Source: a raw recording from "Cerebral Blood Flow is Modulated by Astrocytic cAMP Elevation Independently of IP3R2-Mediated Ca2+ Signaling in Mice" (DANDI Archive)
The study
The authors ask whether a rise in cAMP in mouse cortical astrocytes, which wrap the brain's blood vessels, changes vessel diameter, and whether calcium release through the IP3 receptor type 2 (IP3R2) is needed. Astrocytes express bPAC, a bacterial enzyme that makes cAMP under blue light, delivered by AAV.

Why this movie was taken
It is one of many recordings comparing IP3R2 wild-type and knockout mice given blue light; it was not picked for what it shows. This is an awake IP3R2 wild-type male, 15 weeks old. Somatosensory cortex is seen from above with a one-photon macroscope. Albumin-mScarlet labels blood plasma; astrocyte cAMP and calcium are not shown. Left: fluorescence. Right: smoothed change from the first 14 s (grey none, white brighter, black dimmer; ±5.6%). Bright lines along both walls mean widening, dark lines narrowing, one of each movement. Blue light is on from 14.2 to 15.2 s; its camera leak can dim all vessels then. The clip covers 0 to 89.4 s of a longer recording, 0.6 s per frame, each averaging three raw frames. Sideways shifts were corrected and broad brightness changes divided out. No scale recorded; vessel types are not labelled.

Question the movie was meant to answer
Does the diameter of any surface vessel change after the blue-light pulse, and if so where, when, in which direction and for how long?

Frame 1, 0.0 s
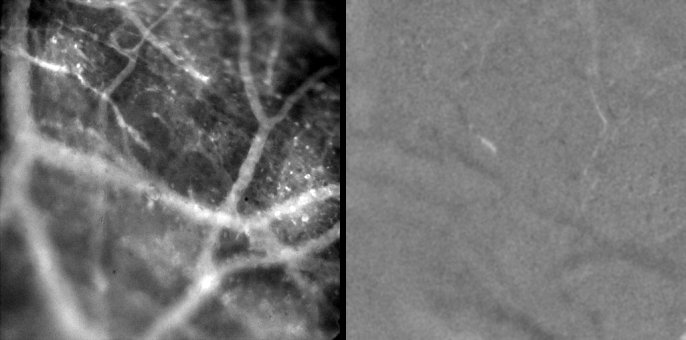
Pial vessels spread over the somatosensory cortex of an awake mouse, their plasma filled with albumin-mScarlet. Broad trunks meet at wide junctions, a thinner Y-shaped vessel runs toward the central trunk, and finer branches lie between them. The wide, smoothly merging trunks are probably veins and the Y-shaped vessel could be an arteriole, but plasma label alone cannot settle this.

Arteriole diameter is set by smooth muscle tone, which neurons, endothelium, arousal and astrocytes all adjust; veins have less muscle and mostly change passively. Astrocyte endfeet wrap vessels within the cortex and contribute to the glial border beneath the pial ones. At 14.2 s, blue light will drive bPAC to make cAMP in these unseen astrocytes, in an animal whose IP3R2 calcium-release pathway is intact.

For now the network sits near its resting calibre: the change map is almost uniformly grey, with no matched lines along both walls of any vessel. A faint bright line follows part of the Y-shaped vessel, too weak and one-sided to call dilation. One short segment between the larger vessels is brighter than its baseline average, probably a capillary briefly holding more plasma and fewer red cells. Such spontaneous fluctuations are the background against which any response must be judged.

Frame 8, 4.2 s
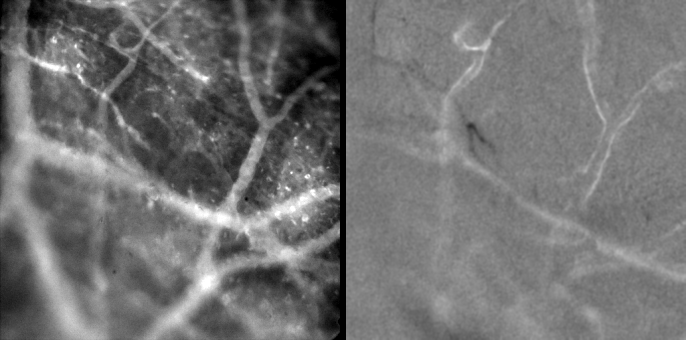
Ten seconds before the light pulse, two slender vessels, the Y-shaped one and the looped one across the cortex from it, are already changing calibre slightly and together. Both show faint bright edges at 0.6 s, dark edges at 2.4 to 3.0 s, then bright lines along much of both walls by 4.2 s, meaning slight narrowing, then widening past baseline. Their shared timing suggests a common drive, probably arousal-linked tone or spontaneous vasomotion in an awake animal, and makes arteriole identity more likely for both. Sparsely sampled heartbeat or breathing pulses, or a small focus shift, could contribute to so quick a swing.

The broad trunks show no matched wall lines; one broad bright band near the central trunk cannot be read as venous dilation. The fine segment beside it flips between brighter and darker, consistent with changing plasma and red-cell content.

bPAC has not been driven by the pulse yet, so this is baseline variability that any later response must exceed or outlast.

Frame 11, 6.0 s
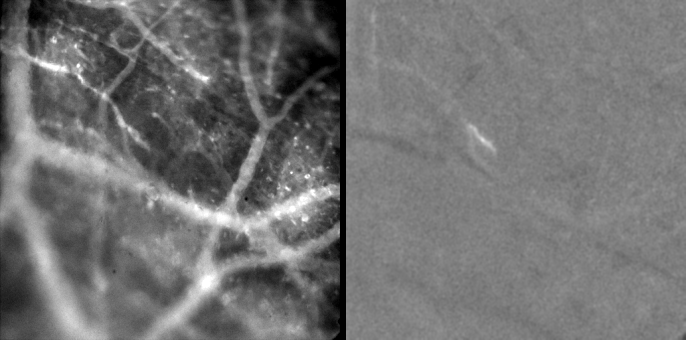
The two slender vessels give up their brief widening together and return to baseline calibre: their paired bright wall lines weaken through 4.8 and 5.4 s and are nearly gone by 6.0 s. This graded, shared relaxation fits smooth muscle regaining tone after a small spontaneous or arousal-linked dilation, again favouring arteriole identity for both. Aliased pulse or breathing remains possible, but a focus shift alone is less likely, because the broad band along the central trunk follows a different course, vanishing within one frame and leaving only faint darkening there. That trunk signal has no matched walls, so it more likely reflects changing plasma and red-cell content or depth than venous calibre.

The fine segment beside the trunk swings from darker to brighter than baseline, as if plasma replaced red cells in it, probably from uneven flow.

With the light pulse still eight seconds away, the transient sets a benchmark: spontaneous widening here can fade within about two seconds.

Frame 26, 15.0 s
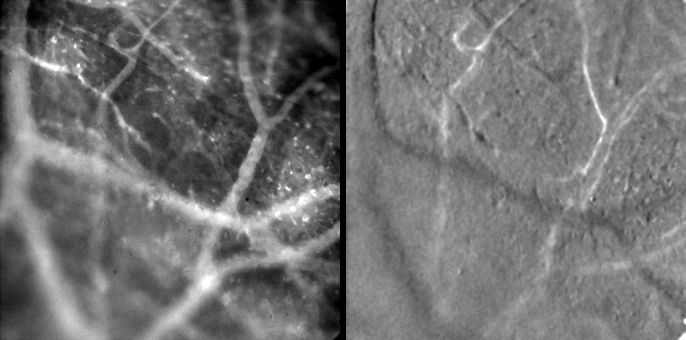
The two slender vessels, the looped and the Y-shaped, start to widen as the light pulse arrives, after several small spontaneous swings. Both narrow at 6.6 and 9.0 s, with a slight widening of the looped vessel between at 7.8 s, and both sit a little below resting calibre from about 11.4 to 12.6 s. At 14.4 s, within the pulse, they are barely wider than at rest; by 15.0 s bright lines follow the walls of both, the looped vessel and the Y's left arm about 11 to 12% wider and the stem about 9%, exceeding the earlier fluctuations. The lines continue along their courses across the central trunk. That common pattern strengthens the arteriole reading.

Light leak probably explains the dimmer trunks, but would not brighten these walls. The Y's wall lines are unequal, though, and the tissue between vessels suddenly takes on a relief-like texture, so the mouse probably moved and residual brain movement contributes.

Smooth muscle is probably relaxing. Astrocyte cAMP could have begun to act, but so soon, arousal, movement or a direct effect of light is as plausible: blue light alone lowers smooth muscle calcium and dilates arterioles in mice without any light-sensitive protein (PMC5290324). Whether it lasts beyond the pulse will be the test.

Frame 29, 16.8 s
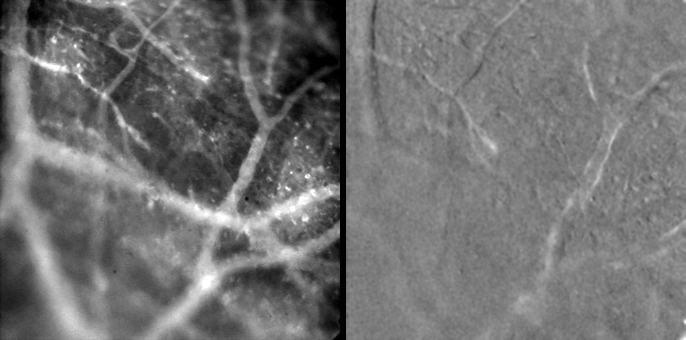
The slender vessels reach the peak of a strong shared widening just after the pulse, then mostly return to baseline. At 15.6 s, paired bright lines flank the Y-shaped vessel's stem, both arms and the looped vessel, which are roughly 14 to 19% wider than at rest, about two to three times the largest swing before the pulse for the Y. With both walls bright, sideways movement cannot explain it, so smooth muscle really relaxes. The Y's twig, both continuations across the central trunk and the branch near the lower junction brighten too, so that branch is probably arteriolar despite its resemblance to the trunks.

Tone recovers unevenly: by 16.8 s the looped vessel is slightly narrow, while the Y-shaped stem stays faintly wide. The episode lasts only about two seconds, so this is not a sustained response.

Its timing links it to the pulse: in five other recordings of this study, including two from knockouts, arterioles also widen within about one to two seconds of the light. So the light, or the animal's reaction to it, probably triggered this. Such speed suits arousal or a direct effect of light on smooth muscle at least as well as astrocyte cAMP signalling.

The trunks' dimming persists faintly to 16.2 s, so light leak alone probably does not explain it; more red cells or altered depth could contribute.

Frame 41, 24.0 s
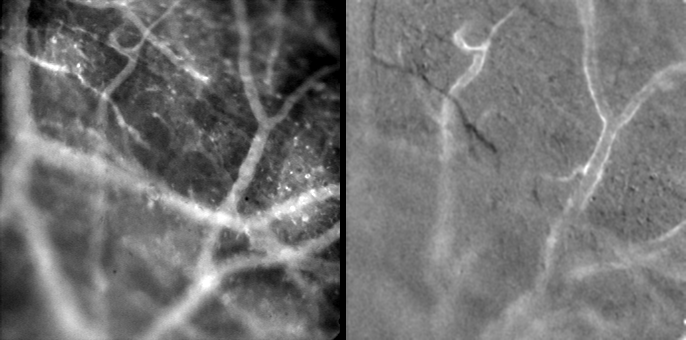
The slender vessels let the light-associated widening go, then dilate again, clearly but not as strongly as at 15.6 s. The looped vessel and parts of the Y-shaped one narrow slightly at 18.0 s. Both widen briefly at 19.2 s, return near baseline through 22.8 s, and by 24.0 s have bright lines along both walls of much of their length, the looped vessel about 14% wider and the Y's stem about 9%. A fine twig off the Y-shaped stem, the branch near the lower junction and the looped vessel's continuation across the central trunk brighten too, as expected if smooth muscle relaxes along connected arterioles.

This dilation has a likely trigger: at 23.4 s, one frame earlier, the tissue takes on the same relief-like texture as at 15.0 s, so the mouse probably moved. In other awake mice even brief twitches and whisks dilate cortical arteries (PMC8802326). A delayed astrocyte cAMP effect nearly nine seconds after the pulse remains possible, but the movement makes it less necessary.

The fine segment darkens at both 19.2 and 24.0 s, perhaps because upstream dilation delivers more red cells that displace labelled plasma, though it flickers at other times as well. The central trunk brightens only slightly, at 19.2 and 21.6 to 22.2 s, without matched wall lines, so venous widening remains unsupported.

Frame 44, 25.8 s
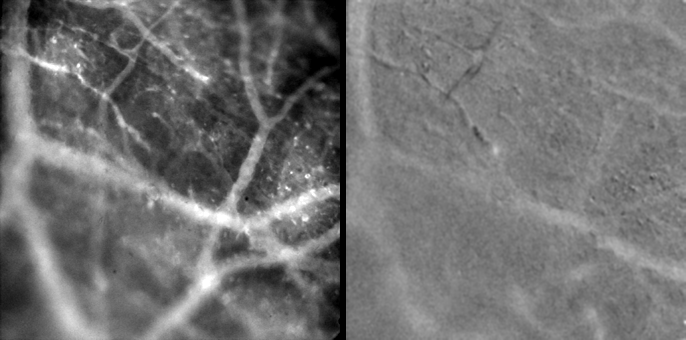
The arterioles reach the top of this dilation at 24.6 s and do not hold it: smooth muscle tone returns within about a second. Paired bright walls along the looped and Y-shaped vessels sharpen at 24.6 s, with both 11 to 15% wider than at rest, then fade sharply by 25.2 s. By 25.8 s the Y is near resting calibre, while paired dark lines along the looped vessel show narrowing past baseline. The branch near the lower junction fades a little later than the looped vessel.

So far the vessels show repeated brief swings rather than a maintained response. Together with the movement just before this one, that favours arousal-linked tone, though cAMP could still amplify it; such a rapid fall also leaves room for aliased breathing or pressure changes.

The central and left trunks brighten as the arterioles narrow, perhaps because blood volume or plasma content shifts toward veins, but without matched walls venous widening is unproven. The fine segment's darkening shrinks to a short stretch, loosely supporting its link to arteriolar dilation.

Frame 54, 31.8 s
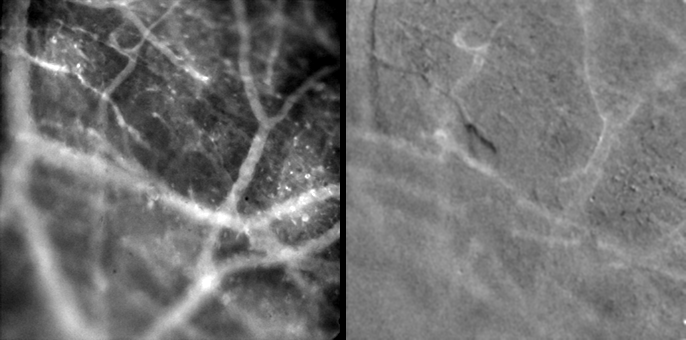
Both slender vessels stay near resting calibre for several seconds, then widen together at the end of the interval. Between 26.4 and 31.2 s they change only slightly, the looped vessel dipping to about 6% narrower by 30.6 s. One wall of the Y's stem looks bright from 28.8 s, but the opposite wall stays at baseline and the stem is not measurably wider, so this is a small shift or more plasma in the lumen rather than held dilation. At 31.8 s bright walls return on the looped vessel and along the Y's stem and arms, each about 4 to 5% wider.

The shared timing again points to a common drive on smooth muscle, with arousal at least as plausible as a delayed cAMP effect. The one-sided signals fit residual movement: at 28.8 and 31.8 s the central trunk brightens along one border, and from 28.8 s the left trunk darkens along one, which does not establish venous calibre change.

The fine segment brightens at 27.0 to 27.6 s and again at 30.0 to 30.6 s, and darkens at 28.2 to 28.8 and 31.8 s. It alternates every few seconds even while the arterioles barely change, so local red-cell flow or depth shifts matter more than my simple link to arteriolar dilation allowed.

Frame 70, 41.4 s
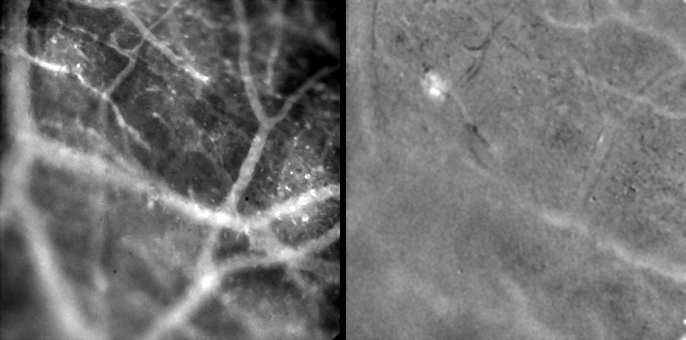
The arterioles dilate together for about three and a half seconds, then smooth muscle tone returns and calibre keeps swinging. Widening continues at 32.4 s, falters at 33.0 s just as the relief-like texture of movement reappears, and peaks at 34.2 s, 19 s after the pulse ends, with bright lines paired along the Y's stem and the looped vessel, about 8% and 13% wider. The Y's twig and the branch near the lower junction brighten too. This is less than at 15.6 or 24.6 s. Both vessels have faded by 36.0 s, widen again slightly at 36.6 to 37.2 s, and the looped vessel is narrow at 37.8 s and again at 40.2 to 41.4 s, while the Y stays close to baseline. A movement again accompanies the dilation, so arousal explains it more simply than delayed cAMP does.

A patch beside the looped vessel's junction with a fine vessel begins to brighten at about 32.4 s and grows through both arteriolar phases, so it is neither dilation nor constriction. Local plasma pooling or escape of labelled albumin could explain it. The central trunk's late brightening lacks matched walls. The fine segment is nearly neutral at 33.6 s, with the arterioles already wide, further weakening its proposed link to arteriole calibre.

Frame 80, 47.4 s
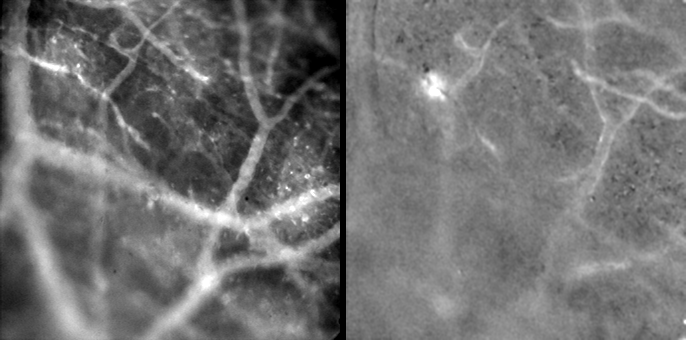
The arterioles swing in calibre again and end slightly widened, about 32 s after the light pulse. Both main vessels show bright walls at 42.6 s. By 43.2 s the looped one is narrowed and the Y nearly at baseline. Both widen at 45.6 s, the looped one fades at 46.2 s, and by 47.4 s paired lines run along the Y's stem and arms and the looped vessel, with the lower-junction branch brightening too. A flip within 0.6 s is fast for smooth muscle, so aliased breathing or pulse pressure probably rides on any slower arousal- or cAMP-driven relaxation.

The central trunk often brightens as the looped vessel narrows, still without matched walls. The bright patch keeps growing through both arteriolar phases; plasma pooling or albumin leakage fits this better than calibre. Thin wavy lines crossing the Y's arms roughly double in brightness over this interval, whichever way the arterioles move, so they are probably separate meningeal structures, not arteriolar dilation.

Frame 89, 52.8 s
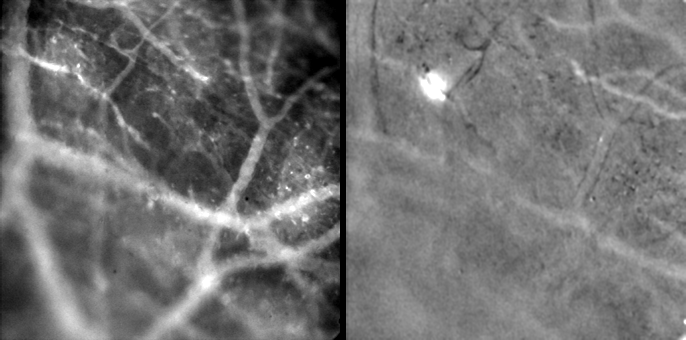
The arterioles hold a modest dilation for about three seconds, their longest uninterrupted one so far, then smooth muscle contracts and carries the looped vessel well below resting calibre. From 47.4 through 49.8 s bright walls run along the Y's stem and arms, the looped vessel and its continuation, and the lower-junction branch, strongest at 49.2 s, 34 s after the pulse, with the looped vessel about 10% and the Y about 7% wider. The widening fades by 50.4 s; the looped vessel narrows from 51.0 s and is about 11% narrow by 52.2 to 52.8 s, when paired dark lines also flank the Y's stem, only slightly narrowed. The stem's interior stays relatively bright between them, as expected of narrowing rather than general dimming.

This ordered decline over about three seconds suits smooth muscle better than the earlier one-frame flips. No movement texture precedes it, which favours spontaneous network-wide vasomotion or a quieter shift in arousal; cAMP may still enlarge the swings, but nothing here isolates its effect.

The central trunk changes little as the arterioles constrict and shows no paired walls. The patch keeps growing through both phases, supporting plasma pooling or leakage.

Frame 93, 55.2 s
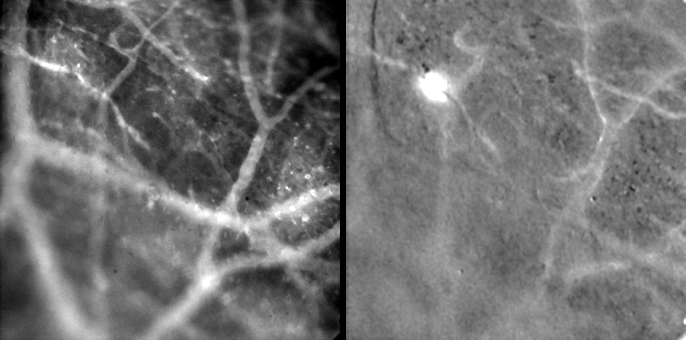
Smooth muscle lets go again: the arterioles climb from below resting calibre to widened in about 2.4 s, 40 s after the pulse. The looped vessel's narrowing is gone by 53.4 s, while the Y's stem keeps faint dark walls. Both brighten slightly at 54.0 s, ease at 54.6 s, and by 55.2 s brighten along with the Y's twig, their continuations across the central trunk and the lower-junction branch. The stepwise rise suggests a slow loss of tone with pulse or breathing on top. However, brightening fills much of the looped vessel and favours one side of the Y's left arm, so plasma content or movement probably contributes.

The central trunk does the opposite, brightest at 53.4 s and near baseline at 55.2 s, hinting at blood shifting between arterioles and probable veins.

The fine segment turns from dark to bright, consistent with plasma replacing red cells. Recurring swings, rather than maintained dilation, still cannot separate cAMP from arousal.

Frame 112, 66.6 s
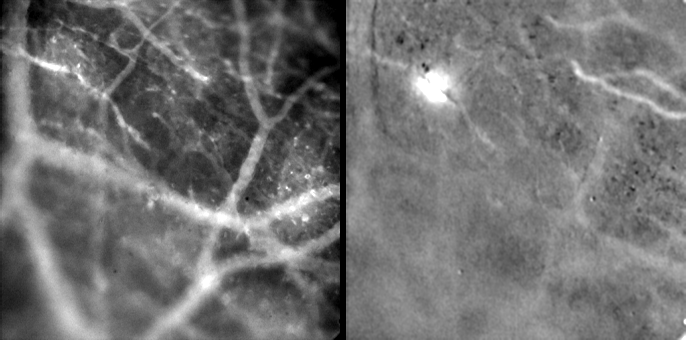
The arterioles finish a strong dilation, swing twice more, then settle near or below resting calibre by about 50 s after the pulse. At 55.8 s sharp paired walls line the Y's stem and arms and the looped vessel, each about 9 to 13% wider than at rest, and the continuations and lower-junction branch brighten. No movement texture accompanies this peak, so arterioles here can dilate this far without visible motion. Tone returns unevenly: at 57.0 s the Y's stem keeps bright walls while the looped vessel is almost neutral; both widen again at 57.6 s, and by 58.8 s the looped vessel is narrowed between paired dark lines with the Y near baseline. Both widen modestly at 60.6 to 61.2 s, then stay nearly flat from 63.0 s, the looped vessel slightly narrow at 66.6 s. Smaller swings suggest that arousal or vasomotion is easing, or that any cAMP effect is fading; no lasting dilation remains.

The wavy lines crossing the Y's arms brighten as the arterioles quiet, supporting separate meningeal structures, perhaps shifting in depth or plasma content. The fine segment brightens at 58.8 and 66.6 s, when the looped vessel is narrow, loosely reviving their link. The patch stops brightening at its centre but its diffuse halo broadens, compatible with albumin that has leaked and is spreading.

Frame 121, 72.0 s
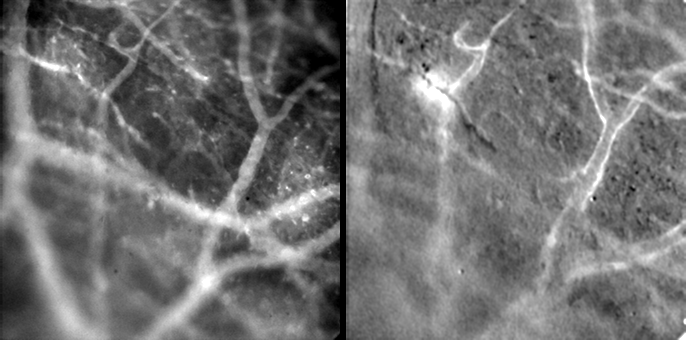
The arterioles break their quiet spell and dilate about as strongly as just after the pulse, some 57 s later. A weaker widening at 67.2 to 67.8 s fades by 69.6 s, and the looped vessel is slightly narrow at 70.2 s. Widening resumes at 70.8 to 71.4 s, and by 72.0 s sharp paired walls line the Y's arms and stem and the looped vessel, about 13 to 15% wider than at rest, with the continuations across the central trunk and the lower-junction branch also bright. Such a late rebound weakens my suggestion that arousal or a cAMP effect was simply fading.

The tissue regains the relief-like texture seen at 15.0, 23.4 and 33.0 s, so the mouse probably moved, favouring arousal-linked smooth muscle relaxation. The wavy meningeal lines begin to dim at 69.6 s, about two seconds before, and stay low as the arterioles open; in other awake mice most dural vessels constrict during locomotion while pial ones dilate (PMC4181491), though a depth shift could also explain this.

The fine segment flips from bright to dark, again suggesting that more red cells enter during dilation. The patch dims at its centre while its halo holds or widens, as expected if a brief escape of labelled albumin were spreading; pooling or changing depth fits this less well.

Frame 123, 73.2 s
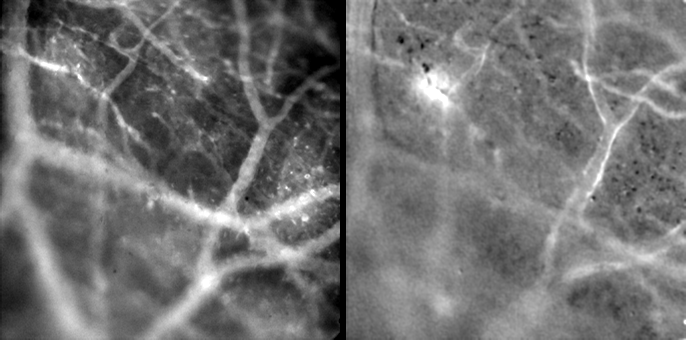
Both arterioles complete their dilation and then give up more than half of it within 0.6 s, about 58 s after the pulse. At 72.6 s the looped vessel and the Y's stem and arms are all about 15 to 16% wider than at rest, with paired bright walls although the relief-like texture has already gone, so residual movement cannot account for the widening. By 73.2 s the looped vessel is only modestly wide and its continuation across the central trunk has nearly faded. The Y's stem remains bright, mainly along one wall, and its twig fades. As after earlier peaks, smooth muscle of the looped vessel seems to recover slightly faster, perhaps from different local drive or resting tone; a short bout of movement or arousal still explains this at least as well as cAMP.

The wavy meningeal lines stay relatively dim, with only part of their length brightening as the arterioles narrow. The fine segment turns from dark to patchily bright over the same frames, modestly supporting its link to upstream dilation. The central and left trunks brighten slightly and diffusely, without matched walls that would show venous widening.

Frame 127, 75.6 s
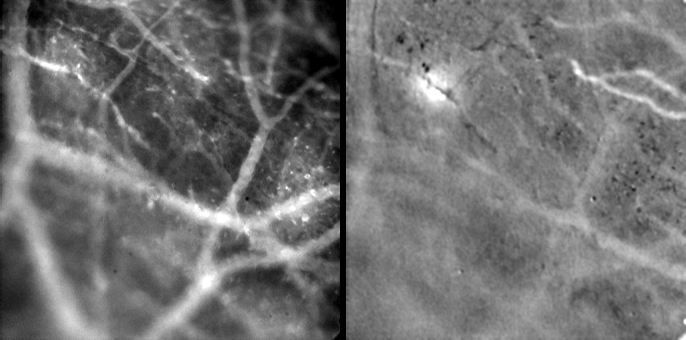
The arterioles finish giving up their late dilation, and smooth muscle brings the Y near resting calibre and the looped vessel slightly below it about 60 s after the pulse. The looped vessel is already close to neutral at 73.8 s, while the Y's stem keeps a fading bright wall, then only a diffuse glow from 74.4 s. By 75.6 s thin paired dark lines mark the looped vessel as narrowed by about 5%. From its rise at 71.4 s this episode lasts a little over two seconds, much like the transient before the pulse. That suits arousal-linked vasomotion better than a sustained cAMP effect, though cAMP could still influence its size.

As the arterioles settle, the central trunk brightens along its course by 75.6 s without paired walls, again suggesting a shift in plasma content toward a probable vein rather than venous widening. The wavy meningeal lines brighten further, from refilling or changing depth.

The fine segment brightens at 73.8 to 74.4 s but darkens by 75.6 s with no dilation upstream, weakening its revived link. A thin dark line also cuts the patch along the fine vessel, which appears darker against the brightened tissue around it; red cells within it or slight defocus could contribute.

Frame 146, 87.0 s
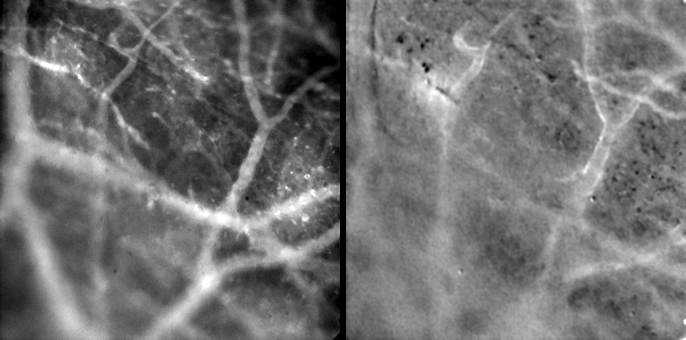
The arterioles pass through two more constrictions and end dilated about 72 s after the pulse, so their tone still swings rather than settling. Paired dark lines along the looped vessel mark narrowing of about 10% at 76.2 s, with the Y's left arm narrow too. Slight relief at 77.4 s gives way to narrowing again at 79.2 to 79.8 s, when the Y's left arm narrows and its stem is only marginally below rest. The vessels recover at 80.4 to 81.0 s, lapse, widen modestly at 83.4 s and ease at 84.6 to 85.2 s. By 87.0 s, bright walls run along the looped vessel and the Y's arms and stem, with the twig, the continuations across the central trunk and the lower-junction branch brightening too. Shared smooth muscle relaxation explains this best. Its lateness and recurrence fit vasomotion or arousal at least as well as cAMP.

The central trunk again does the opposite, brightest at 76.2 s, raised at 79.2 s and fainter at 87.0 s, supporting shifting blood content without proving venous calibre change. The fine segment is near neutral at this peak, further weakening its link to dilation. The patch's centre fades across both phases while its halo stays broad, favouring a brief albumin escape that has ended and is dispersing or clearing over pooling inside a vessel.

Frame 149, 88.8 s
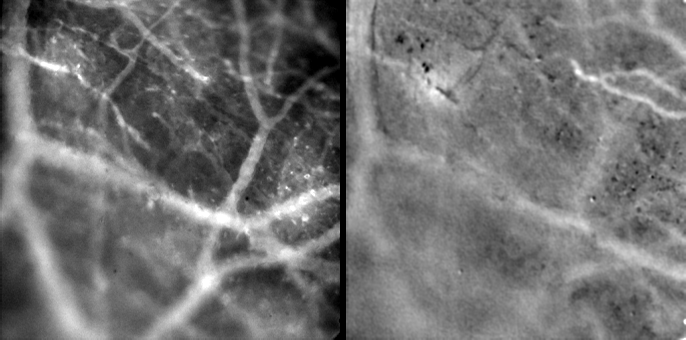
The arterioles peak once more, then smooth muscle brings them down within about a second, 73 s after the pulse. At 87.6 s paired bright walls sharpen along the Y's stem and arms while the looped vessel is still wide, each about 9 to 10% above rest. By 88.2 s the looped vessel is nearly neutral and the Y only partly dilated; by 88.8 s dark lines mark the looped vessel as narrowed, and the Y's stem keeps just a diffuse glow. The looped vessel again recovers first and overshoots, supporting a real difference in tone or local drive.

The wavy meningeal lines and central trunk brighten as the arterioles constrict. This recurring opposition suggests linked shifts in blood content, or depth changes with movement; matched venous walls are still absent. The fine segment darkens from 87.6 to 88.2 s, overlapping the peak and its fall, so its link to dilation stays weak.

Across the clip the arterioles widen repeatedly for seconds without holding it. The dilation at 15.6 s was larger than any swing before the pulse and was matched only at 72.6 s, so the light probably triggered one brief response among spontaneous ones; cAMP may contribute, but arousal, movement and direct light effects are not excluded.

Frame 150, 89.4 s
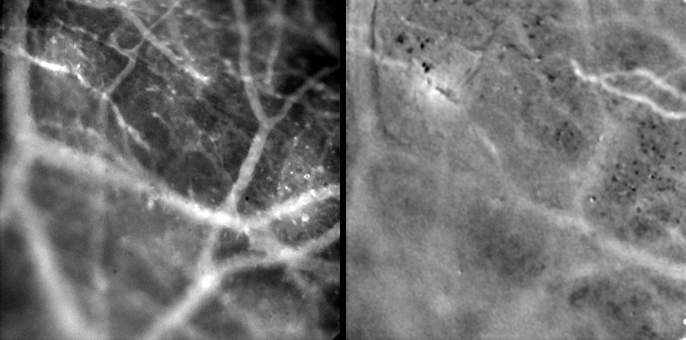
The looped arteriole stays constricted as the clip ends, 74 s after the pulse. Its dark wall lines look thinner than at 88.8 s, but the whole vessel has brightened slightly and its lumen remains about 8% narrower than at rest, so smooth muscle tone has not yet eased. The Y's stem is near resting calibre, with only a diffuse glow and no clear paired walls, while its left arm is still a little narrow.

The central trunk's upstream half and the left trunk lose much of their brightening although the looped vessel has not recovered, so their opposition to arteriole calibre is only loose and shows no venous calibre change. The wavy meningeal lines stay bright. The fine segment goes from near neutral to bright within this frame, probably as plasma replaces red cells there.

The clip therefore ends with arterioles at or slightly below resting calibre after repeated short swings. The light was followed by one brief, strong dilation but no maintained change, and without a no-light or no-bPAC comparison, a cAMP effect cannot be separated from arousal or a direct action of light.

